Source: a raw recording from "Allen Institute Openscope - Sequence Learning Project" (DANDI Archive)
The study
Head-fixed mice on a running wheel passively watch three 2 s natural movie clips (A, B, C) while two-photon microscopy images four visual cortical areas at two depths each, before, during and after training on the sequence A-B-C. It asks whether cortical neurons come to predict a learned sequence, and whether this is common to several areas.

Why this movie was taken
It is one excerpt of many, not chosen for what it shows, from a session with clips and grey screen in random order and no earlier training on record. Awake female mouse 687158, 126 days old, Cux2-CreERT2;Camk2a-tTA;Ai93; lateromedial visual cortex (LM), 176 µm deep, 68 min into the session. GCaMP6f in upper-layer excitatory neurons brightens when a cell fires. Left: fluorescence. Right: dF/F against each pixel's median in this clip, 0% black to +71% white, so steady brightness is removed; flickering speckle is noise. 142 frames over 59.32 s, about 0.42 s apart, each averaging 4 raw frames; 1.15 µm pixels, smoothed, motion-corrected by the authors. Stimuli change every 2 s from 0.8 s; A starts at 14.8, 46.8, 48.8 and 56.8 s. Mean running is 0 cm/s at 30-36 and 57-60 s, 4-6 at 3-6 and 54-57 s, otherwise 17-47.

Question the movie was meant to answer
Does fluorescence in this field change over time, where, and is any change related to the stimuli or to running?

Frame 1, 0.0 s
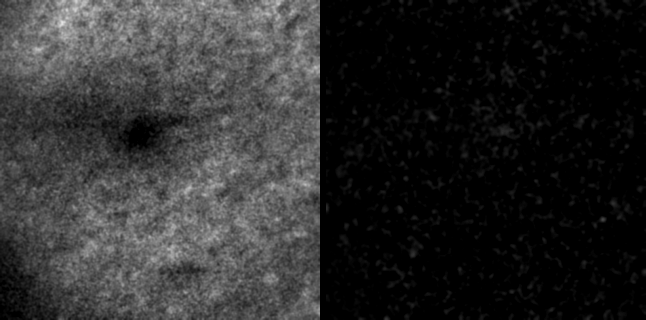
This is layer 2/3 of the lateromedial visual area, where excitatory pyramidal neurons receive input from primary visual cortex and other areas, exchange signals with their neighbours and project on to other cortex. When one fires, calcium enters through voltage-gated channels and binds GCaMP6f, which brightens within tens to hundreds of milliseconds and fades more slowly as calcium is cleared, so brief bursts should outlast the spikes themselves. Upper-layer cells typically fire sparsely. The experiment asks whether they follow the natural clips, running-related arousal, or ongoing internal activity; with no earlier training on record and clips in random order, a learned A-B-C prediction is not expected yet.

The tissue shows resting fluorescence, mostly a dense mottle that is probably neuropil, the mesh of labelled dendrites and axons, with few cell bodies standing out. The dark central spot with its lateral band, and the smaller dark streak below, are probably blood vessels or their shadows, since vessels lack indicator and blood absorbs light.

The mouse is running fast but the screen is blank grey, and the population is near its baseline, with only faint scattered dF/F speckle. The lack of visual drive is the likeliest reason. No cell is clearly active, although isolated spikes could go undetected: in V1 of mice of this genotype only about 40% of single spikes were detected even at high resolution [PMC8060029].

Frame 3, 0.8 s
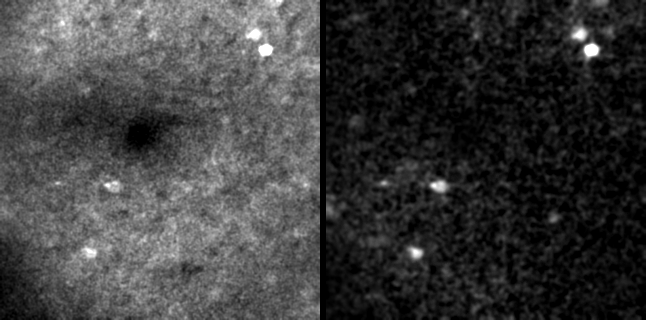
A sparse handful of pyramidal neurons has just fired, probably in short bursts, as clip C replaces the grey screen. Four soma-sized spots, including an adjacent pair about 22 µm apart, are now bright in GCaMP6f where 0.4 s earlier there was almost nothing. The lower cell of the pair exceeds the +71% ceiling. Calcium entering with each spike adds up faster than pumps clear it, so the rise is steep, while most other cell bodies stay dark, as expected of sparse upper-layer firing.

The neuropil responds too: the tissue between the active cells brightens by about 5% across the whole field within one 0.4 s step, which probably reports many axons and dendrites carrying the new visual input. In V1, neuropil responds to visual stimuli more reliably than single cells do [PMC5519560].

The strongest cell was already a faint ring at 0.4 s, the shape expected when indicator fills the cytoplasm but not the nucleus, so its activity probably began before the clip. The other three could be answering its onset, but frames averaged over 0.4 s cannot settle this. Running was fast throughout, so it may raise excitability but does not alone explain this timing.

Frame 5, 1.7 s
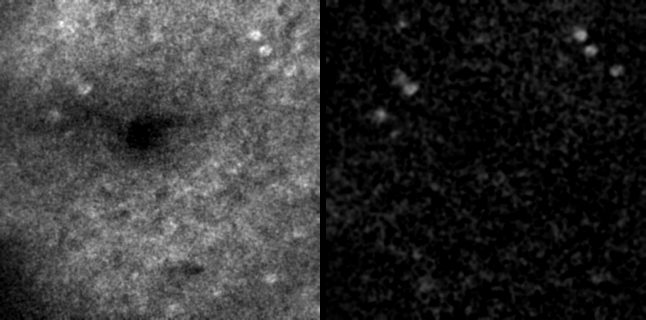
Activity has passed from one small group of pyramidal neurons to another and is now subsiding, about 0.9 s into clip C. By 1.3 s three previously quiet cells fired strongly, one near the original pair and two beside the vessel shadow, while the two isolated cells active at 0.8 s fell almost to baseline. The upper cell of the pair stayed bright as its partner dimmed, so even neighbours were not firing in step. By 1.7 s these five cells are dimmer, and a faint spot persists beside one of the vessel-side cells.

The neuropil stays about 5% above its usual level at 1.3 s and falls to 2% by 1.7 s, so the wider network's response to the clip's start is also brief.

The decline of the cells probably reflects calcium being pumped out and GCaMP6f releasing it once bursts ended; near-complete loss within 0.4 s is plausible for brief bursts.

The three late cells follow the clip's onset by about half a second, as visual responses could, and successive clip features could recruit different cells. One presentation cannot exclude spontaneous firing, and running continued throughout, so locomotion alone does not explain the turnover.

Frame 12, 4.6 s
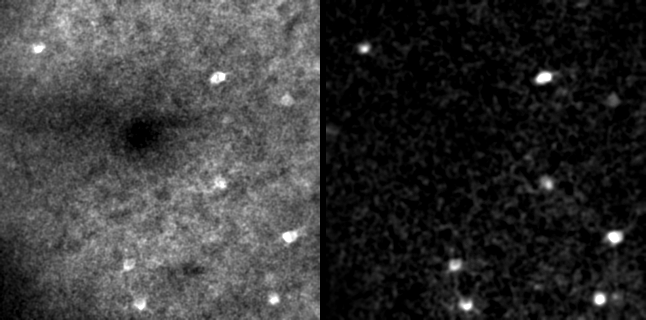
The active set keeps turning over through the end of clip C and into clip B, and by 4.6 s a larger group of pyramidal neurons, about eight cells, is lit at once. First, a cell at the left edge fired strongly at 2.1-2.5 s, 1.3-1.7 s into clip C, its GCaMP6f signal passing the +71% ceiling, but it was faint by 3.4 s, as expected once firing stops and calcium is cleared. A few other cells lit briefly at 2.5 s. After clip B began at 2.8 s, an upper-left cell fired at 3.8 s and is still fading, and two cells above and right of the vessel flickered at 4.2 s.

Most of the larger group jumped up within one 0.4 s step, but two near the bottom were already faintly active at 3.8 and 4.2 s, so their rise began before the 4.8 s stimulus change. The group could reflect a feature late in clip B, the change at its end, or a spontaneous burst of shared input.

Running slowed to 4-6 cm/s from about 3 s, so more speed cannot explain the increase, although the slowing itself might matter. Neuropil brightens by only 2-3% with the group, far less than the cells, so this is not a field-wide brightness change.

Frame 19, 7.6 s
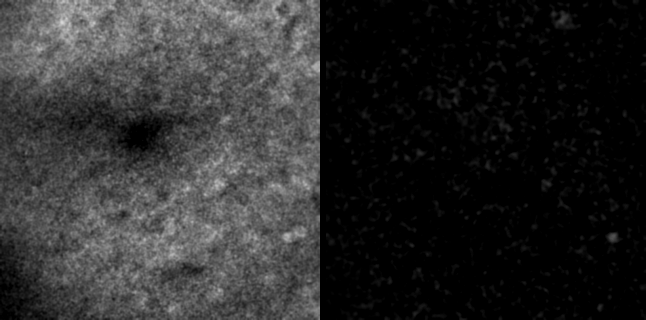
Clip B has now played twice, and much the same group of pyramidal neurons fired near the end of each showing. Most of the eight cells lit at 4.6 s had faded by 5.5 s. The strongest right-hand cell brightened further at 5.0 s, with short extensions that are probably proximal dendrites, so it likely kept spiking while calcium outpaced clearance.

In the second showing, two cells above and right of the vessel fired again at 6.3 s, 1.5 s into the clip, as they had at 4.2 s. By 6.7 s the strong right-hand cell, the central one, one of the lower pair and, weakly, the upper-right one had rebounded from low levels, joined by a new cell at the left. Rising again after decay means renewed firing, not lingering calcium.

The match is in timing as well as identity: the group came up about 1.8 s after each start of B. A feature late in B, or the clip's end, therefore probably drives it, although two showings could still coincide by chance. Running was slow at the first and fast by the second, so speed is a poor explanation.

At 6.8 s the screen went grey. By 7.6 s only faint traces remain and the neuropil has dropped about 5%, as expected when visual drive stops.

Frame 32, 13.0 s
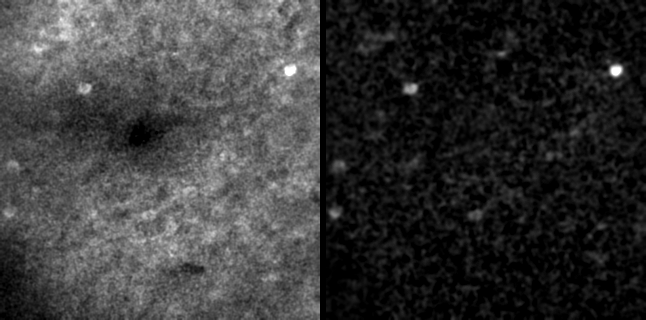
The late-B group of pyramidal neurons fires a third time, between two grey screens that leave the population almost silent. Under grey, cells and neuropil are quiet at 8.4 s. Clip B starts at 8.8 s: the strong right-hand cell fires early at 9.3 s, and at 10.1 s, 1.3 s into the clip, the two cells above and right of the vessel light up as they did at that point in both earlier showings. By 10.9 s the right-hand, central, lower, upper-right and left cells of the group are bright together, about 2 s after the clip began.

Three showings with the same cells in the same order make spontaneous firing a poor explanation. A visual feature late in B, or the clip's end, probably recruits them.

The grey screen then silences the field again by 11.8-12.2 s although the mouse keeps running fast, so locomotion without visual input does little here. Clip C follows at 12.8 s, and at 13.0 s one cell far right passes the +71% ceiling while another lights beside the vessel band. Both also fired early in the first clip C, so they probably respond to its opening. Neuropil rises by about 5% with the clip, which accounts for the changed tissue texture.

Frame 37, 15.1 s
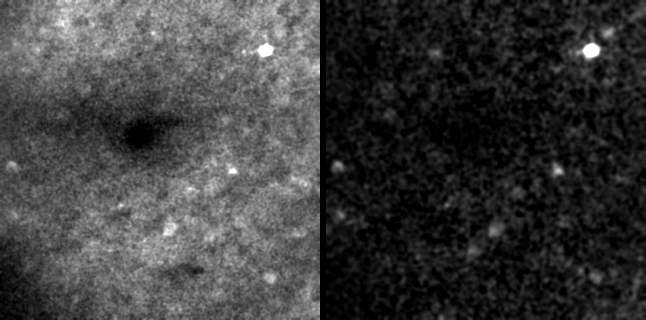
A new set of pyramidal neurons becomes active around the onset of clip A at 14.8 s, after the clip C set had fired and cleared its calcium. The right-hand cell held its signal through 13.5 s, then faded over about a second, as expected of GCaMP6f once spiking stops. The cell by the vessel band dimmed and brightened again at 14.3 s, probably a second burst. The left-edge cell passed the ceiling at 14.3 s, 1.5 s into clip C. It also fired 1.3-1.7 s into the earlier clip C and in neither B nor grey, so a late feature of C probably drives it.

By 15.1 s an upper-right cell exceeds the ceiling, with a short extension that is probably a proximal dendrite, and several weaker cells join it. This is the lower cell of the adjacent pair that was bright as the first clip C began, now firing without its partner, so it is not exclusive to A. Its timing fits a response to A's onset, which repeats can test.

The neuropil brightens to about 6% above its median at the same time, as it did when the first clip C began. This probably reports widespread visual input and explains the grainier background. Fast running throughout does not explain the switch.

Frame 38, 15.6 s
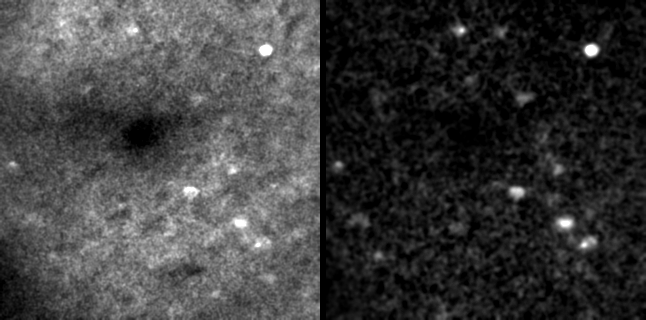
Clip A is now about 0.8 s old, and a second group of pyramidal neurons has joined the upper-right cell. Within one 0.4 s step, three sites below and to the right of the vessel shadow brightened strongly in GCaMP6f, the lowest perhaps two touching cells, along with a cell near the top and a weaker one above and right of the vessel. Meanwhile the previously brightest mid-right cell dimmed, and several weak cells fell to near baseline.

The upper-right cell stays past the ceiling, so it may still be spiking or just clearing a large calcium load. Visual input typically reaches mouse cortex within about 0.1 s, so the later recruits are probably driven by features further into the clip, by recurrent input, or by spontaneous activity, rather than by its onset.

The neuropil is at its brightest so far, about 6% above its median, so a strong, widespread input accompanies the recruited cells. This brightening probably also blurs the vessel's side branch. Running remains fast, as it was when the field was silent under grey.

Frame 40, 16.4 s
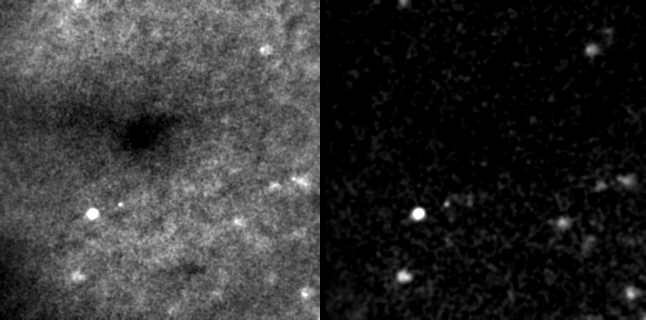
As clip A nears its end, activity passes to a third set of pyramidal neurons while the earlier two sets clear their calcium. A lower-left cell fires by 16.0 s, with a faint thin line leading from it that is probably a dendrite, and is dimming slightly by 16.4 s. A cell above it goes from faint to past the ceiling in one step, while cells at the right edge and lower right build more gently, suggesting fewer spikes.

The upper-right cell fades clearly only at 16.4 s, so it may have kept spiking into the clip, although saturation hid its peak. Of the second group, the cell nearest the vessel is lost by 16.0 s, but its two neighbours hold until then before fading, so they were not driven identically.

These recruits come before the 16.8 s change, and could follow later features of A or be spontaneous. A's repeats can test this order. Running is still fast. Neuropil falls back from 6% above its median at 15.6 s to nearly its median, so the widespread input belongs mainly to the first part of the clip.

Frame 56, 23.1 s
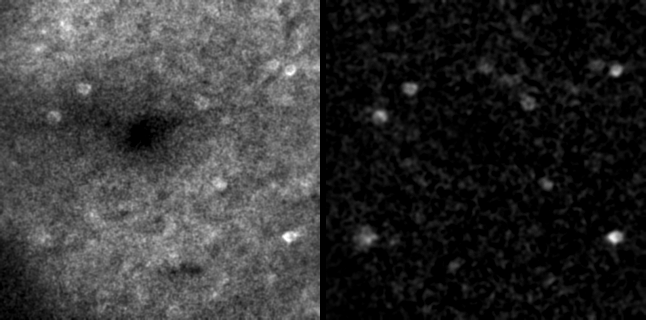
The population follows the screen: it answers clip C, falls silent under grey, then produces the late-B and early-C groups in turn. About 0.4 s into the clip C that began at 16.8 s, two cells beside the vessel band fire, the same two that fired at that point in the first C. At 18.1-18.5 s the left-edge cell exceeds the ceiling almost alone, its third burst 1.3-1.7 s into C. By 19.8-20.6 s, under grey, the field is nearly silent while the mouse runs fast, so locomotion alone does not drive this firing.

Clip B returns at 20.8 s with modest neuropil brightening. A cell above and right of the vessel lights at 21.9-22.3 s, and by 22.7 s the familiar late-B cells are up again, right-hand, central and lower, for the fourth time in four showings.

By 23.1 s, just into the next C, about seven cells are lit, several as cytoplasmic rings. They are mixed: the right-hand cells at lower right and centre are late-B cells losing their calcium, while one far right and two beside the vessel band are early-C cells newly firing. One clip's ending and the next clip's opening therefore recruit separate cells that overlap for a moment.

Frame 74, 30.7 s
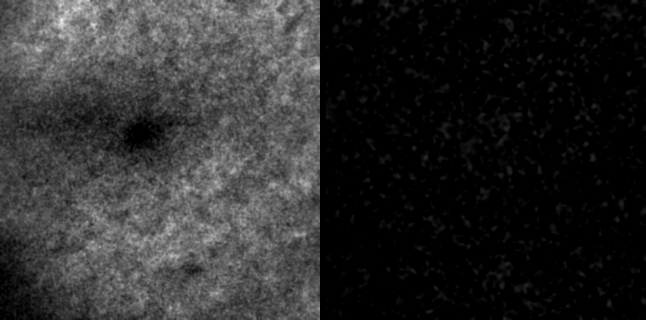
The population repeats its responses to clips C and B, then falls quiet under grey. By 24.4 s the earlier group has nearly all dimmed, while the left-edge cell exceeds the GCaMP6f ceiling about 1.6 s into clip C. It has done so in all four showings of C so far, near the same moment, and at that moment of no other stimulus, so a late feature of C probably drives it.

The grey screen from 24.8 s brings near-silence by 25.7 s, with neuropil about 3% below its median, during fast running. One cell right of the vessel fires at 26.9 s as clip B starts, and another farther right at 27.8 s. Several weak cells toward the upper right and right edge appear at 28.2 s.

Then the late-B group fires for the fifth time: by 29.0 s, 2.2 s after B began, the upper-right cell exceeds the ceiling and the central, right-hand and lower cells are bright together. At 29.4 s only the upper-right one is still clear. This next stimulus is grey, so no new clip is needed to trigger them; late B, or its disappearance, is enough.

At 30.7 s, after almost 2 s of grey, no cell is clearly active and the mouse has stopped running. The same quiet under grey at 25.7 s during fast running means stopping need not be the cause.

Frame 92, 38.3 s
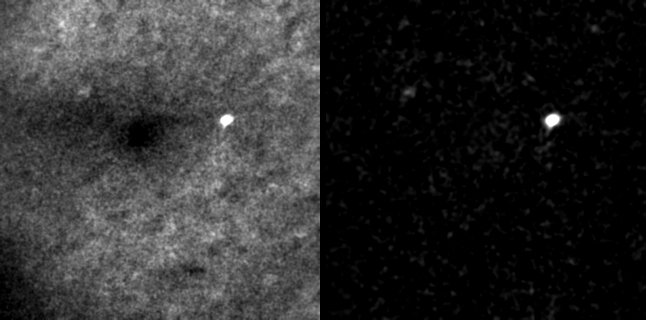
The left-edge pyramidal neuron fires late in clip C even though the mouse is standing still, and a long grey screen then leaves the population almost silent. Within 0.4 s of the clip's start at 30.8 s, an upper-left cell passes the ceiling and the far-right early-C cell lights up; the two early-C cells by the vessel band do not. The upper-left cell is fading by 32.0 s. At 32.4 s, 1.6 s into the clip, the left-edge cell is bright, weaker and briefer than during running. Its stimulus preference therefore survives rest, while other C cells drop out and different ones join.

Three grey screens in a row follow from 32.8 s. Cells and neuropil stay low, so the quiet is explained by lack of visual drive, with rest as a possible further cause.

A few weak upper cells appear at 36.6-37.4 s. Running has resumed when, at 38.3 s, a neuron right of the vessel exceeds the ceiling, with a short tail that is probably a proximal dendrite; it was only faint at 37.9 s. The screen is still grey, so this burst is not driven by a clip. Returning locomotion or ongoing internal activity could cause it, and one event cannot tell them apart. Locomotion raises activity in V1 but its sign varies across higher visual areas [PMC8967903].

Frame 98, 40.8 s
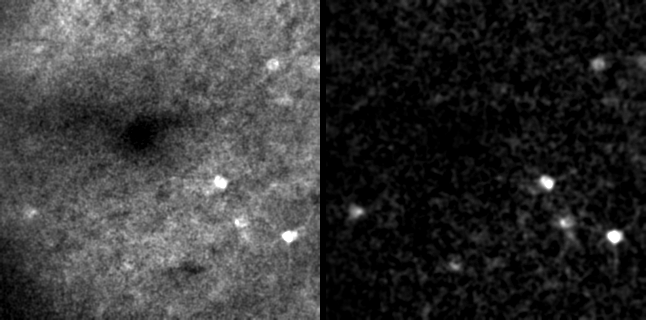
Clip B returns after the long grey and again builds toward its late group of pyramidal neurons, about six of them lit by 40.8 s. Before it starts, the strong cell right of the vessel is still past the GCaMP6f ceiling at 38.7 s and an upper-left cell peaks; both dim over the next 0.4 s. After the 38.8 s change, a lower-left spot with a thin branch, probably a dendrite, persists to 39.5 s, when two upper-left cells are lit. These fade by 40.0 s.

At 40.4 s, 1.6 s into the clip, a right-edge cell flares and is gone one step later. It has fired more weakly at about this point in several earlier showings of B. By 40.8 s the central and right-hand cells below and right of the vessel jump up strongly, one trailing a probable dendrite, with the left and lower members of the group.

This is the sixth showing of B and the sixth time this core has risen about 2 s in, so its firing belongs to the end of B rather than to the coming clip C. The neuropil rises by 3-5% soon after B starts and again with the group, which explains the grainier background. Running was fast at both quiet and active moments, so speed alone explains neither.

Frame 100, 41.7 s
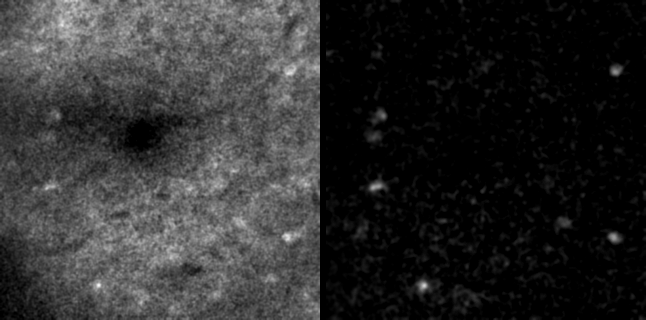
Clip C has just begun, and its early group of pyramidal neurons takes over as the late-B group clears its calcium. By 41.2 s a far-right cell exceeds the GCaMP6f ceiling, a cell by the vessel band lights up with a weaker one nearby, and another brightens above and right of the vessel. These fired at the same stage of earlier C clips, so the response to C's opening is repeatable, if not complete every time. The far-right cell's neighbour, about 22 µm away and lit at 40.8 s, goes dark as it rises: it had fired with the late-B group at 22.7 s too, so the two take turns because they prefer different moments of different clips.

By 41.7 s two more cells are active at the lower left, while the far-right cell has already dimmed.

The B group does not decay together: the cell nearest the vessel falls sharply by 41.2 s, its middle neighbour brightens, and the lower-right cell stays past the ceiling until then. The latter two probably kept spiking longer.

Neuropil drops by about 3% from 41.2 to 41.7 s, as it does about a second into most showings of C, and this probably accounts for the darker background. Fast running continues.

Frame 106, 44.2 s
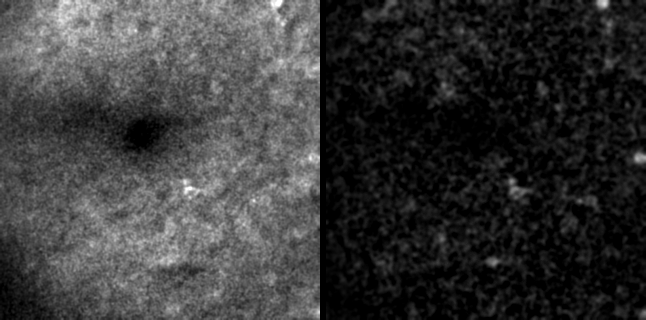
The left-edge neuron fires again late in clip C, and clip B then starts a new round. Dark at 41.7 s, the cell passes the GCaMP6f ceiling by 42.1 s, about 1.3 s into C. It stays there at 42.5 s, then fades to faint by 43.3 s as calcium clears. This is its sixth burst at this delay in six showings of C, and it has never fired at this delay in A, B or grey. Most of the population is quiet meanwhile, so a general rise in arousal is a poor explanation.

After clip B begins at 42.8 s, three upper-left neurons and one below and right of the vessel are lit by 43.3 s. The last brightens further by 43.8 s, probably through continued spiking.

At 44.2 s, 1.4 s into B, the upper-left cells have faded and so has most of that bright soma, at a rate common for brief bursts here. A separate cell about 13 µm from it lights faintly as a ring, and the right-edge cell that fired at this point in earlier Bs is active again. The background rises across the field by about 6% because the neuropil has brightened, as it does, usually more weakly, late in many showings of B. The tissue stays aligned, so a focus shift is not needed to explain the turnover.

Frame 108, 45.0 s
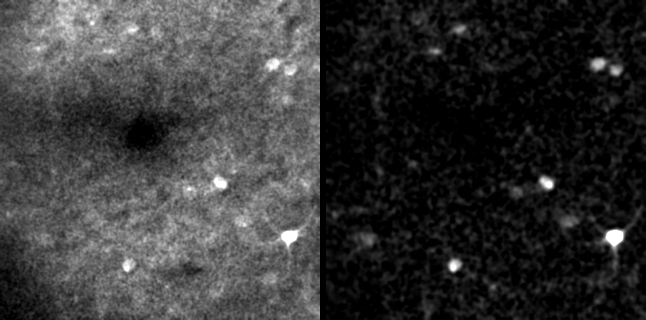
The late-B group of pyramidal neurons fires for the seventh time in seven showings, straddling the change to clip C at 44.8 s. By 44.6 s three neurons below and right of the vessel are lit, with another at the lower edge. By 45.0 s they have diverged: the one nearest the vessel brightens, the middle one drops to a diffuse patch, and the right-hand one passes the GCaMP6f ceiling with several thin processes, probably proximal dendrites, so it likely kept spiking as calcium accumulated. A lower cell climbs from a faint ring to bright. All but the middle one have fired at this point in every B.

An upper-right pair appears in one step at 45.0 s. One of the two fired late in B before, and its far-right neighbour early in most Cs, so their shared timing probably joins two separate responses, to the end of one clip and the start of the next. Running stayed fast throughout.

The neuropil is still about 3% above its median, little less than at 44.2 s, so the tissue-wide response lasts through the group's firing. The faint ring beside the central cell persists, as a separate weakly active neuron. The middle cell's abrupt dimming fits calcium clearance.

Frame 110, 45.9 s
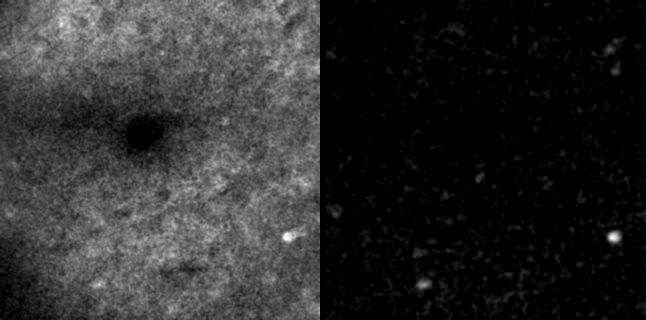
The burst is ending about 1.1 s into clip C, with pyramidal neurons dropping out at different rates. By 45.4 s the bright cell nearest the vessel and the lower cell have lost most of their GCaMP6f signal, so both had probably stopped spiking. The upper-right pair diverges: the member that fires late in B fades as the early-C one brightens, but both are almost dark by 45.9 s. Their shared onset therefore did not mean a shared response.

The lower-right cell outlasts the rest, still very bright at 45.4 s and dimmer, but clear, at 45.9 s. Its larger calcium load probably takes longer to clear, although a few more spikes could also prolong it. One weaker lower-left cell is newly lit; it fired about a second into some earlier showings of C too.

Neuropil falls from about 3% above its median to 2% below, as it does about a second into most showings of C, so the tissue's visual drive is probably weaker at this stage of the clip. Running remains fast, so the burst did not end because the mouse stopped.

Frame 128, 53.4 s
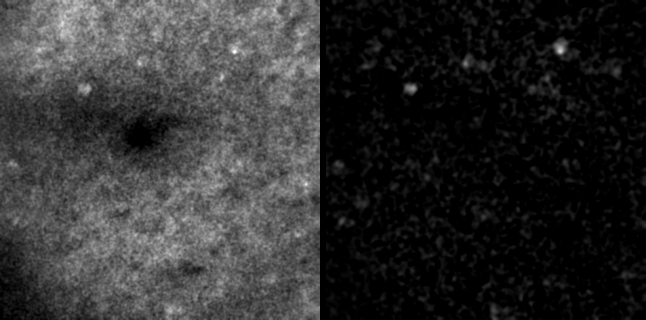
Clip A plays twice here and recruits some of the same pyramidal neurons, at the same delays, as at its first showing. A cell near the top fires about 0.8 s into A at 47.5 and 49.6 s, as at 15.6 s, and a lower-left cell about 1.2 s in at 48.0 and 50.1 s, as at 16.0 s. A lower-right cell passes the ceiling early in the first repeat and is bright again early in the next, having been weak in the original. The strong upper-right onset cell returns, weakly and then clearly. The cluster below and right of the vessel mostly does not, so responses are repeatable but vary from showing to showing. The top cell also fired at 46.3 s, late in C, so it is not exclusive to A.

The left-edge cell follows C alone: it passes the ceiling at 46.3 s, 1.5 s into C, so its signal at 47.1 s is leftover calcium. It is dark 1.6 s into A, then very bright 1.4 s into the next C at 52.2 s.

That C also brings back its early cells beside the vessel band and far right at 50.9-51.3 s. One of them is still lit at 53.4 s, so it probably kept spiking. A cell above and right of the vessel flares at 52.6 s. Fast running continues.

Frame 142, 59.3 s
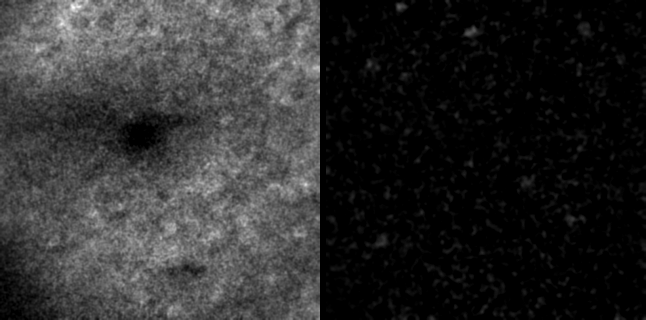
The left-edge neuron again fires late in clip C, while clip A's fourth showing, now with the mouse still, recruits a different set of pyramidal cells. Faint at 53.4 s, the left-edge cell exceeds the GCaMP6f ceiling at 54.3 s, 1.5 s into C. It has now fired in all nine complete showings of C, at rest as well as running, and at this delay in no A, B or grey. The cell by the vessel band also brightens at 54.3 s, so it probably resumed or increased spiking, and both clear by 55.5 s.

The grey screen brings near-silence to 56.4 s, with neuropil about 4% below its median. Clip A then lifts neuropil by about 8% by 57.6 s, so the visual response itself is strong. A cell near the top left fires strongly by 57.2 s with a weaker upper-right cell, others follow at 57.6 s, and by 58.5 s two different cells, below the vessel, are lit. At 59.3 s, just into the next C, only faint traces remain.

None of the main cells shared by the three earlier A showings fires clearly. All of those came during fast running, so the resting state may have changed which cells A recruits, although a shift of gaze could do the same.

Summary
Layer 2/3 pyramidal neurons in LM combine visual, local and state-related input and here fire sparsely. Spikes admit calcium, which brightens GCaMP6f; the signal fades as calcium is cleared. Activity passed between small sets of cells, and these sets followed the screen. Each clip B ended with one group below and right of the vessel and at the field's edges (4.6-5.0, 6.7, 10.9, 22.7, 29.0, 40.8 and 45.0 s). Most showings of C began with another group (1.3, 13.0, 17.2, 23.1, 41.2, 51.3 s), and one left-edge neuron fired late in every complete C. Clip A recruited a varying but overlapping set at 15.1-16.4, 47.1-48.0 and 49.2-50.1 s, and a different one at 57.2-58.5 s with the mouse still. Neuropil brightened by several percent with many clip onsets and sank under grey, when cells fell nearly silent (11.8, 20.2, 25.7, 35.8, 56.0 s). The tissue stayed aligned to within half a micrometre, so sideways movement does not explain these changes.

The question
Yes. Fluorescence changes in scattered cell bodies and in the neuropil, and much of the change follows the stimuli. The left-edge cell is bright 1.3-1.8 s into all nine complete showings of C, and at that delay in none of the 20 other stimuli. The core of the late-B group rises about 2 s into all seven showings of B, whatever comes next. Across cells, activity patterns were more alike between showings of the same stimulus than between different ones, beyond any of 5,000 label shuffles. Neuropil averaged 0.5-1.4% above its median during clips and 1.1% below during grey; a V1 field in the same mouse also dimmed under grey and repeated its patterns. Running is neither required (31.1-32.4, 57.2-58.5 s) nor sufficient for firing: fast running under grey left the field silent. It may still change which cells respond. Some firing is not clip-driven, such as the burst under grey at 38.3 s. With no earlier training on record, one minute in random order cannot test sequence learning.

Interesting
1. The left-edge neuron marks one moment of clip C, even at rest (32.4 s, more weakly). It could detect a brief feature, or integrate input slowly. I am confident of the stimulus and timing, not of the mechanism. Shifting, shortening or reversing the clip would test this: a feature detector should follow the feature's new time. In other recordings most visual cortical neurons prefer particular movie segments [PMC10619982].

2. Neighbours about 22 µm apart have different preferences. In the upper-right pair one cell fires late in some showings of B and the other early in C, so they can light together at the change from B to C yet fade apart (45.0-45.4 s). The late-B group also fires when grey follows, so it answers the end of B or B's disappearance. Freezing or extending B's last frames would separate these.

3. The two clips shown at rest recruited mostly different cells: patterns for C at 30.8 s and A at 56.8 s hardly resembled their running counterparts (correlations near 0, against about 0.3-0.4). Responses across mouse visual areas are more reliable during running [PMC8967903], but with two cases a shift of gaze is an equal candidate. I am unsure. Eye tracking and more resting repeats would decide.

